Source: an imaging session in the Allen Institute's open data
# Layer 1 inhibition in visual cortex changes hands when a still mouse rouses

For 35 minutes this mouse hardly ran, and slow waves came and went through the inhibitory network of her primary visual cortex. Then, within a few seconds, the waves stopped. She began to fidget, later to run, and the waves did not return. Because the same pictures were shown before and after, the session catches one set of inhibitory neurons doing the same job in two brain states.

The surprise lies near the surface. Layer 1 inhibitory cells are usually thought of as agents of arousal, yet here about two in five were most active when the mouse was motionless. Strong visual patterns also suppressed most layer 1 cells, while exciting most inhibitory cells 280 µm below them.

## The circuit and the experiment

Inhibitory neurons at different depths control different parts of the cortical circuit. Layer 1 holds the dendritic tufts of pyramidal cells and the axons that bring them feedback from other areas. Its sparse resident neurons are inhibitory, and they regulate that input. In the middle layers, where signals from the eye arrive through the thalamus, most inhibitory neurons are parvalbumin cells, which act near the cell body, or somatostatin cells, which act on dendrites.

The mouse, a seven-month-old female, made the fast calcium indicator jGCaMP8s in inhibitory neurons of all types. Two planes, each 400 µm wide, were imaged together 43 times a second for 63 minutes, with some leakage of signal between them. They yielded 49 cells at 75 µm depth and 48 at 355 µm. I call these the layer 1 cells and the deep cells. The deep plane is probably in or near layer 4, and the upper one may graze layer 2. The type of each cell is unknown.

There was no task. The mouse stood on a running disc and saw 1,092 drifting gratings, each for two seconds, with a one-second gap. The gratings moved in eight directions and varied either in contrast (5 to 80%, drifting at 1 Hz) or in drift rate (1 to 15 Hz, at 80% contrast). Both series ran twice, with six minutes of grey screen in between. The logged stimulus times were 20 seconds early and have been shifted, and the contrast and rate of each grating were inferred from its numbered label.

Activity is given as a percentage of each cell's floor, the fluorescence of its quietest moments. All measurements come from this one session; results from other work are marked as such.

## Stillness brings waves, and slow gratings can set off a faster rhythm

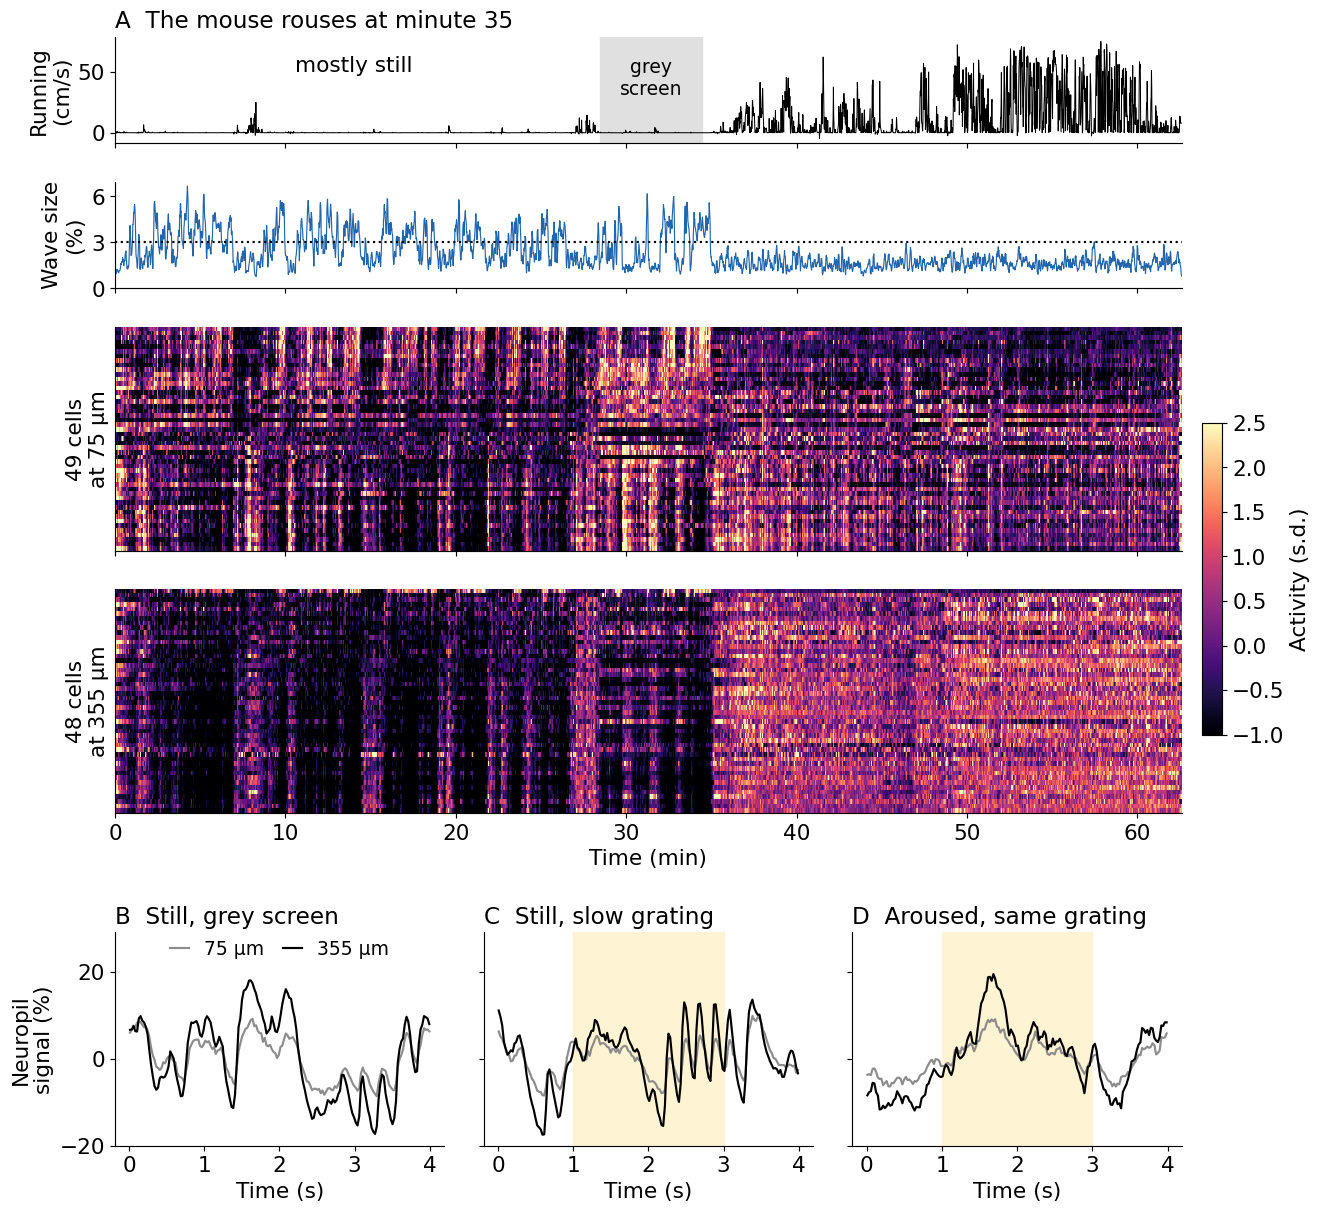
*Running, wave size and the activity of every cell over the hour, with cells that favour stillness at the top of each plane. Below are three chosen examples of the neuropil signal; shading marks a grating.*

The mesh of inhibitory axons and dendrites between the cell bodies, the neuropil, reports the summed activity of the network. In the still mouse it rose and fell irregularly, most distinctly at 2 to 3 Hz. Large waves, meaning fluctuations at 1.5 to 6 Hz with a typical size above 3% of the deep neuropil's brightness, filled 44% of the first 35 minutes. They filled about 0.1% of the remaining 28. Running rose from 1% of the time to 43%. She no longer paused for even ten seconds, and the waves stayed away during the shorter pauses that had earlier brought them on.

Before the switch, the waves followed the mouse's smallest actions. They were present 80% of the time once she had been motionless for ten seconds, and only about 10% of the time in the two seconds after any movement of the disc. That is the opposite of what shaking of the brain would produce. The cell bodies took part too: 95 of the 97 rose and fell broadly in step with the neuropil, or 83 if its glow is subtracted from them in full.

This looks like the synchronised state of quiet rest, in which cortical cells alternate together between firing and near silence. Without measurements of the pupil or brain voltage, rest cannot be told from drowsiness. The cause of the switch is also unknown. It came about 30 seconds after the gratings resumed, so their return did not immediately rouse her.

In the resting state the network could also break into a run of regular beats near 5 Hz. Gratings drifting at 1 Hz with at least 20% contrast produced such a burst on 23 of 86 still trials, counting as a burst anything stronger than 95% of still moments on the grey screen. Fainter gratings did so on 3 of 33 still trials, gratings of 2 or 4 Hz on about one in five, and fast gratings of 8 or 15 Hz on none of 32. In the restless mouse after the switch, the effective slow gratings produced no bursts in 198 trials.

The rhythm is five times faster than the stimulus, so the brain must generate it. Other work has found spontaneous and visually evoked 5 Hz bouts in mouse visual cortex (White and colleagues, 2026) and has tied similar rhythms to the loop between thalamus and cortex (Nestvogel and McCormick, 2022), though a thalamic origin is disputed. My guess is that a slow grating tips a resting loop into ringing, whereas a fast one keeps interrupting it.

## Layer 1 has cells for stillness and cells for arousal

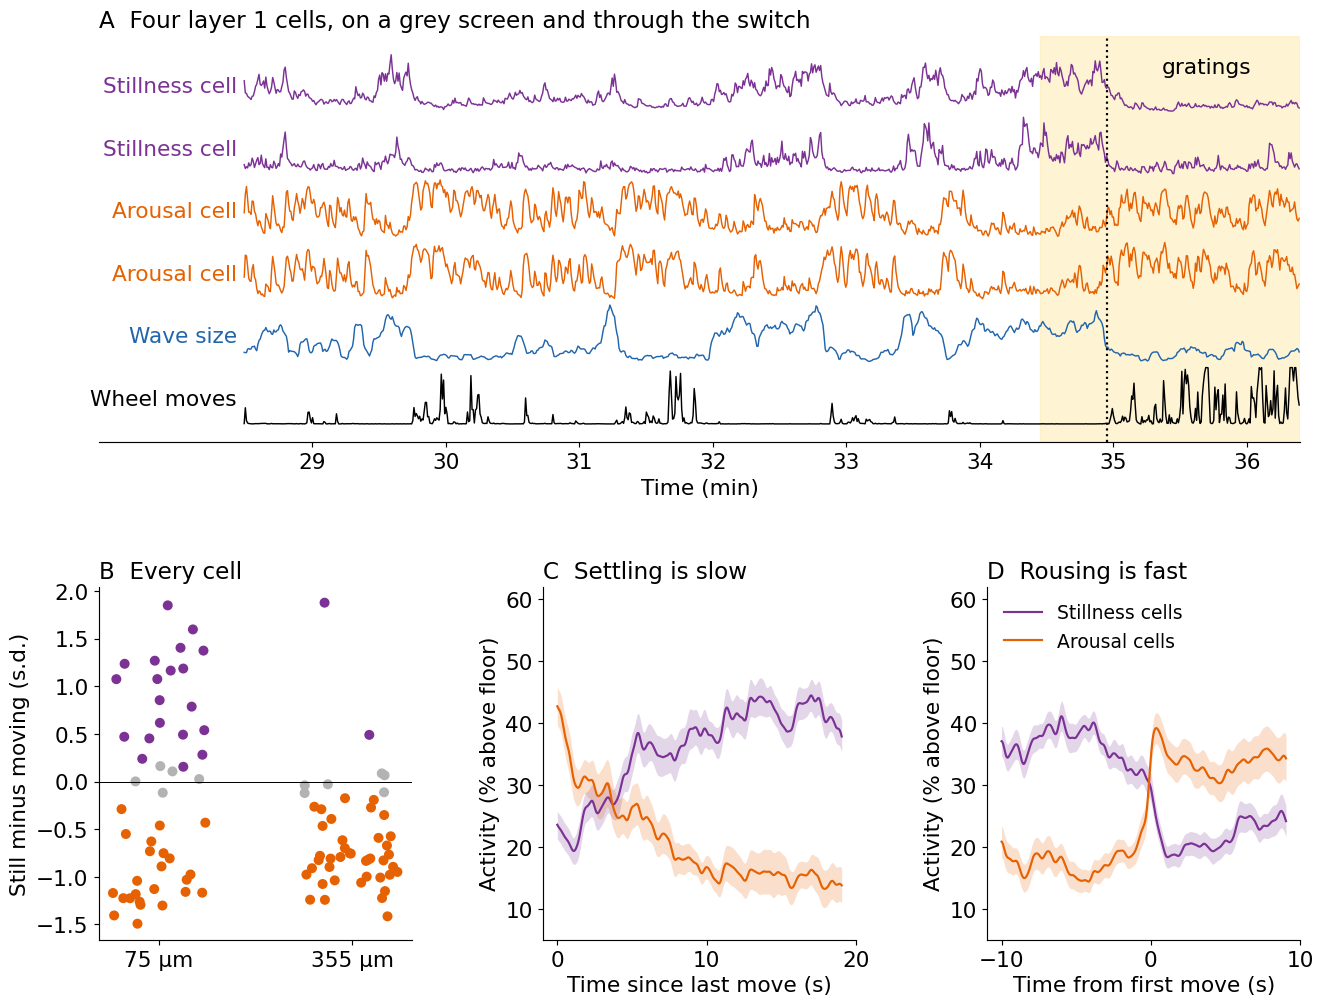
*Layer 1 cells trade places as the state changes, while most deep cells favour movement. The lower curves average the two layer 1 groups over 28 settlings and 51 rousings.*

Comparing long stillness with moments of movement divides the layer 1 cells nearly in half. Twenty of the 49 were more active in stillness and 24 around movement. I call them stillness cells and arousal cells, although the preferences are graded. The typical stillness cell sat 34% above its floor in the motionless mouse and fell to 11% when she moved. The typical arousal cell went the other way, from about 9% to 42%.

The deep plane had almost no such division. Forty of its 48 cells favoured movement and just two favoured stillness. After the lasting switch, 47 deep cells were more active than before, while 15 of the 20 stillness cells in layer 1 were less active.

The preference did not need a stimulus. On the grey screen, which played no part in sorting the cells, 16 of the 20 stillness cells again favoured stillness. All 20 showed their preference in raw fluorescence, so it was not created by removing the neuropil's glow. Movement of the brain is also an unlikely cause: even with the disc at rest, 18 of them were more active when waves were present.

The handover was lopsided in time. After the last movement, stillness cells took about 4.5 seconds to rise halfway, about as long as the waves, and arousal cells took about 3 seconds to fall halfway. Most of the reverse took about a second. The arousal cells were already half risen roughly 0.2 seconds before the disc registered a movement, and the stillness cells, which had been sagging for a few seconds, dropped just afterwards. The cortex therefore slid gradually into rest and left it more abruptly.

Stillness cells also followed individual waves more faithfully than arousal cells did, with a coherence of 0.63 against 0.44 on a scale from 0 to 1. They rode the active phase along with the rest of the network. They were not cells that fire when the others fall silent.

Other work supplies a likely mechanism. Stimulating the basal forebrain excites layer 1 cells through nicotinic acetylcholine receptors (Alitto and Dan, 2013), which would suit the arousal cells. But Bugeon and colleagues (2022) found that inhibitory subtypes favouring rest express more of the receptors through which acetylcholine inhibits. Even among putative neurogliaform cells, a major layer 1 type, they found one subtype that favoured rest and another that favoured running. One rise in acetylcholine could thus push neighbours in opposite directions. Arousal cells might also inhibit stillness cells directly; this recording cannot separate the two ideas.

The deep cells fit that study less neatly. It found that putative parvalbumin basket cells in the upper layers were among those most suppressed by alertness. Here hardly any deep cell was suppressed by it, although many should be parvalbumin cells. Depth, or which cells were bright enough to detect, might account for the difference.

## The two groups are intermingled

A layer 1 cell's nearest neighbour belonged to the same group 45% of the time, no more than the 50% expected by chance. On the grey screen, a stillness cell and an arousal cell only 10 µm apart had a correlation of −0.43. The two arousal cells shown above, 172 µm apart, had a correlation of 0.92 and traced almost the same line.

Those pairs are extremes, but the averages agree. Arousal cells correlated with each other at 0.52, stillness cells with each other at 0.23, and members of opposite groups at −0.11. The arousal cells behave like a team with a common input, perhaps tightened by electrical coupling. The stillness cells are a looser set and may include several types.

Distance still counted for something in layer 1. Mean correlation fell from 0.21 for cells within 100 µm to 0.05 for cells more than 300 µm apart. Among deep cells it barely changed, from 0.31 to 0.28. Whatever drives the deep cells together on a blank screen seems to reach the whole field about evenly.

## Gratings excite most deep cells and suppress layer 1

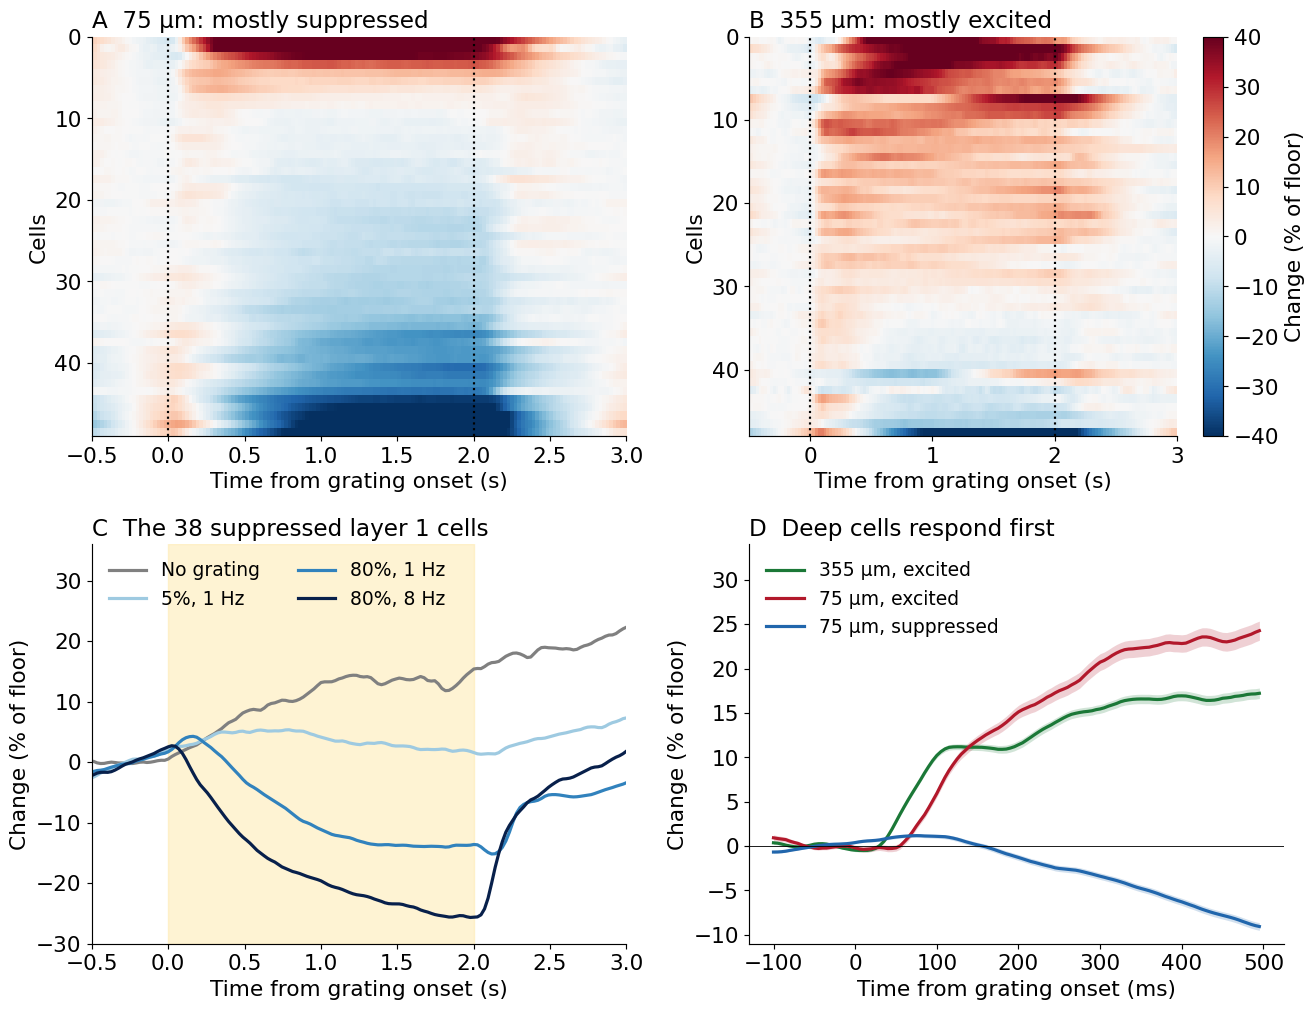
*Responses to 80% contrast gratings at the two depths (A, B, D), and the dependence of suppression on contrast and drift rate (C).*

Averaged over all high-contrast gratings, 38 of the 49 layer 1 cells were suppressed and nine were excited. The deep plane was close to a mirror image, with 32 of 48 excited and ten suppressed. Suppression reached both layer 1 groups: 21 of the 24 arousal cells and 13 of the 20 stillness cells. A typical arousal cell is therefore most active when an alert mouse faces a featureless screen.

Suppression grew with contrast up to about 40%, and then grew further with speed up to 8 Hz. Gratings drifting at 1 Hz suppressed 24 layer 1 cells, and gratings at 8 Hz suppressed 39. The typical drop in the suppressed cells deepened from 6 to 15 percentage points. These figures understate the effect, because the cells had not finished recovering from one grating when the next arrived. On the 28 occasions when a grating was left out, they went on climbing.

The mouse's movements do not explain this. All 38 cells still dipped on trials when the disc was at rest, and raw fluorescence gave a similar count of 40 suppressed cells. Only about half the deep cells, however, were excited in raw fluorescence. The neuropil around them brightened by 3% at 1 Hz but dimmed by 5% at 8 Hz, so fast gratings need not raise deep inhibition as a whole.

The depths responded in order. Excited deep cells began to rise about 50 ms after the grating appeared, and the few excited layer 1 cells followed at about 75 ms. The 25 ms gap, uncertain by about 10 ms, is firmer than either absolute time. The suppressed cells turned downward at around 100 ms and were halfway down by 0.6 seconds, a pace probably limited by the clearing of calcium. When the grating vanished, they regained half the loss in under 0.3 seconds.

This order fits a signal that enters the middle layers and then recruits inhibition aimed at the surface. The obvious candidates are Martinotti cells, somatostatin neurons whose axons climb to layer 1. In auditory cortex they tightly control the sensory responses of layer 1 cells (Abs and colleagues, 2018).

This recording cannot confirm that link, and a withdrawal of excitation from layer 1 remains possible. On repeats of the same grating the two depths tended to rise and fall together, but that tendency vanished or reversed once their shared neuropil signal was allowed for. Suppression was also uneven across the field, affecting 26 of 27 cells in one half and 12 of 22 in the other. A slightly tilted plane that samples different depths could cause this.

Suppression by high contrast is also known in VIP cells, an inhibitory class that responds to faint gratings moving from front to back (Millman and colleagues, 2020). Some of the cells here may belong to it. As a group, however, the suppressed arousal cells showed no reliable direction preference at low contrast.

## The deep cells that prefer fast motion are slow to peak

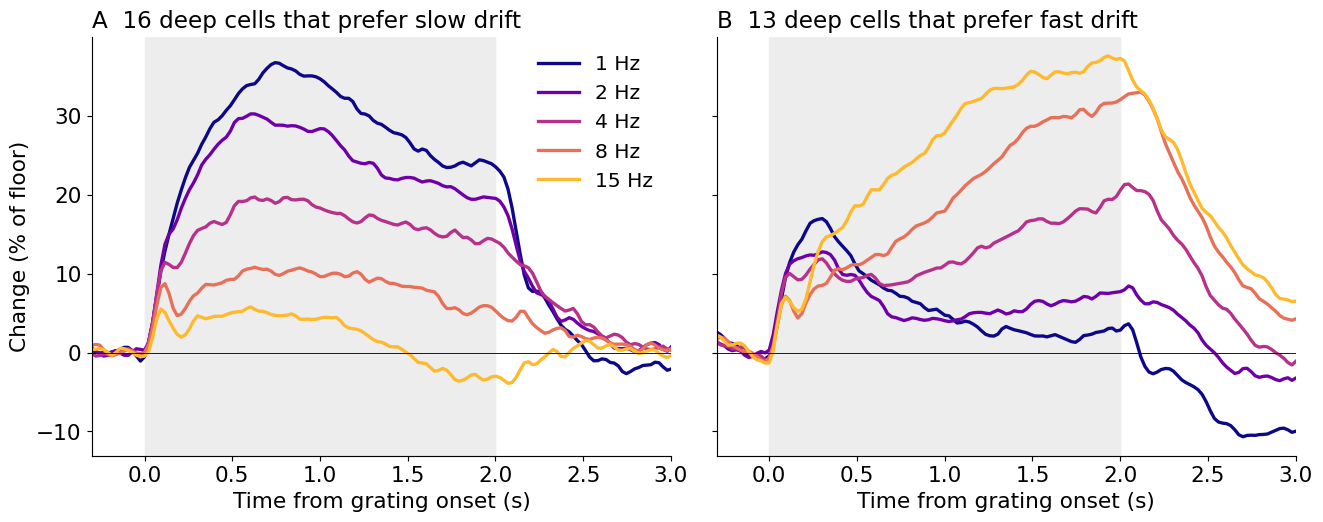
*Mean responses of two sets of deep cells to five drift rates. Shading marks the grating.*

The excited deep cells favoured the two ends of the range of drift rates. Thirteen of the 32 responded best at 1 Hz, ten at 15 Hz and only two at 4 Hz. Comparing the two slowest rates with the two fastest, 16 cells reliably preferred slow drift and 13 preferred fast. None of the nine excited layer 1 cells preferred fast drift.

One might expect cells that like fast motion to have brisk, brief responses. They did the opposite. The slow-preferring cells peaked about 0.75 seconds into their favoured gratings and then faded. The fast-preferring cells gave a small initial jump and then climbed for as long as the grating lasted, peaking at about 1.9 seconds. The difference held when cells were sorted in one half of the session and timed in the other, and on trials without running.

Slow clearing of calcium may contribute, since their signal took about 0.5 seconds to halve after the grating, against under 0.2 in the slow-preferring cells. It is unlikely to be the whole explanation, because the same cells answered a 1 Hz grating with a transient that peaked in a quarter of a second. The size of the climb is less certain, since these are mostly dim cells in a neuropil that darkens during fast gratings. Seven of the 13 showed a clear climb in raw fluorescence, and only three when running trials were also left out.

Excitatory synapses onto somatostatin cells are known to strengthen during repeated firing, whereas those onto parvalbumin cells tend to weaken. A guess is that the climbing cells are somatostatin cells that accumulate rapid input. If so, they could help sustain the deeper suppression of layer 1 by fast gratings. They could also be cells that are gradually released as other inhibition fades.

## Arousal enlarges many visual responses but keeps their sign

Rousing barely changed which cells gratings excited and which they suppressed. Of 89 responsive cells, 82 kept the same sign before and after the switch, and the pattern of responses across cells correlated at 0.94.

What changed was size. The typical excited deep cell rose by 6 percentage points in the long-motionless mouse and by 20 in the running mouse. In layer 1, the drop in suppressed arousal cells grew from 4 points to 21, largely because they now had activity to lose. They began each grating 55% above their floor during running, compared with 8% in stillness. The drop in suppressed stillness cells instead shrank, from about 5 points to 2.

The inhibitory cells also carried more information about the stimulus. Direction of motion affected 44 deep cells and 33 layer 1 cells. From the whole population, the direction of a single held-out grating could be identified on 63% of trials before the switch and 81% after, where chance is 12.5%. Most of the gain came from the deep cells, which improved from 56% to 77%; layer 1 went from 44% to 51%.

It would be natural to blame the waves for the poorer early performance, but losing them brought no clear gain by itself. Before the switch, matched gratings were identified on 54% of trials with waves and 56% without. In smaller matched sets, accuracy was 52% in long stillness, 44% during early fidgeting, 62% in pauses after the switch and 74% during running. Both lasting arousal and running therefore seem to help, running probably by lifting the responses above the noise. Both came late in the hour, so elapsed time may also contribute, as may wider opening of the eyes, which was not measured.

## What this suggests about the circuit

In this patch of cortex, inhibition did not simply rise or fall as a whole. In the deep inhibitory cells arousal and vision reinforced each other, and most were busiest when a running mouse saw a strong pattern. Layer 1 stayed active in both states but used different cells in each, and strong patterns quietened most of them.

If those layer 1 cells inhibit pyramidal tufts, a strong stimulus would lift one source of dendritic inhibition just as deeper sources switch on. That would change which cells control feedback input from one second to the next. This remains a guess, because no pyramidal cells were recorded. The most direct next test is to learn the molecular identity of the stillness cells and of the slowly climbing deep cells.

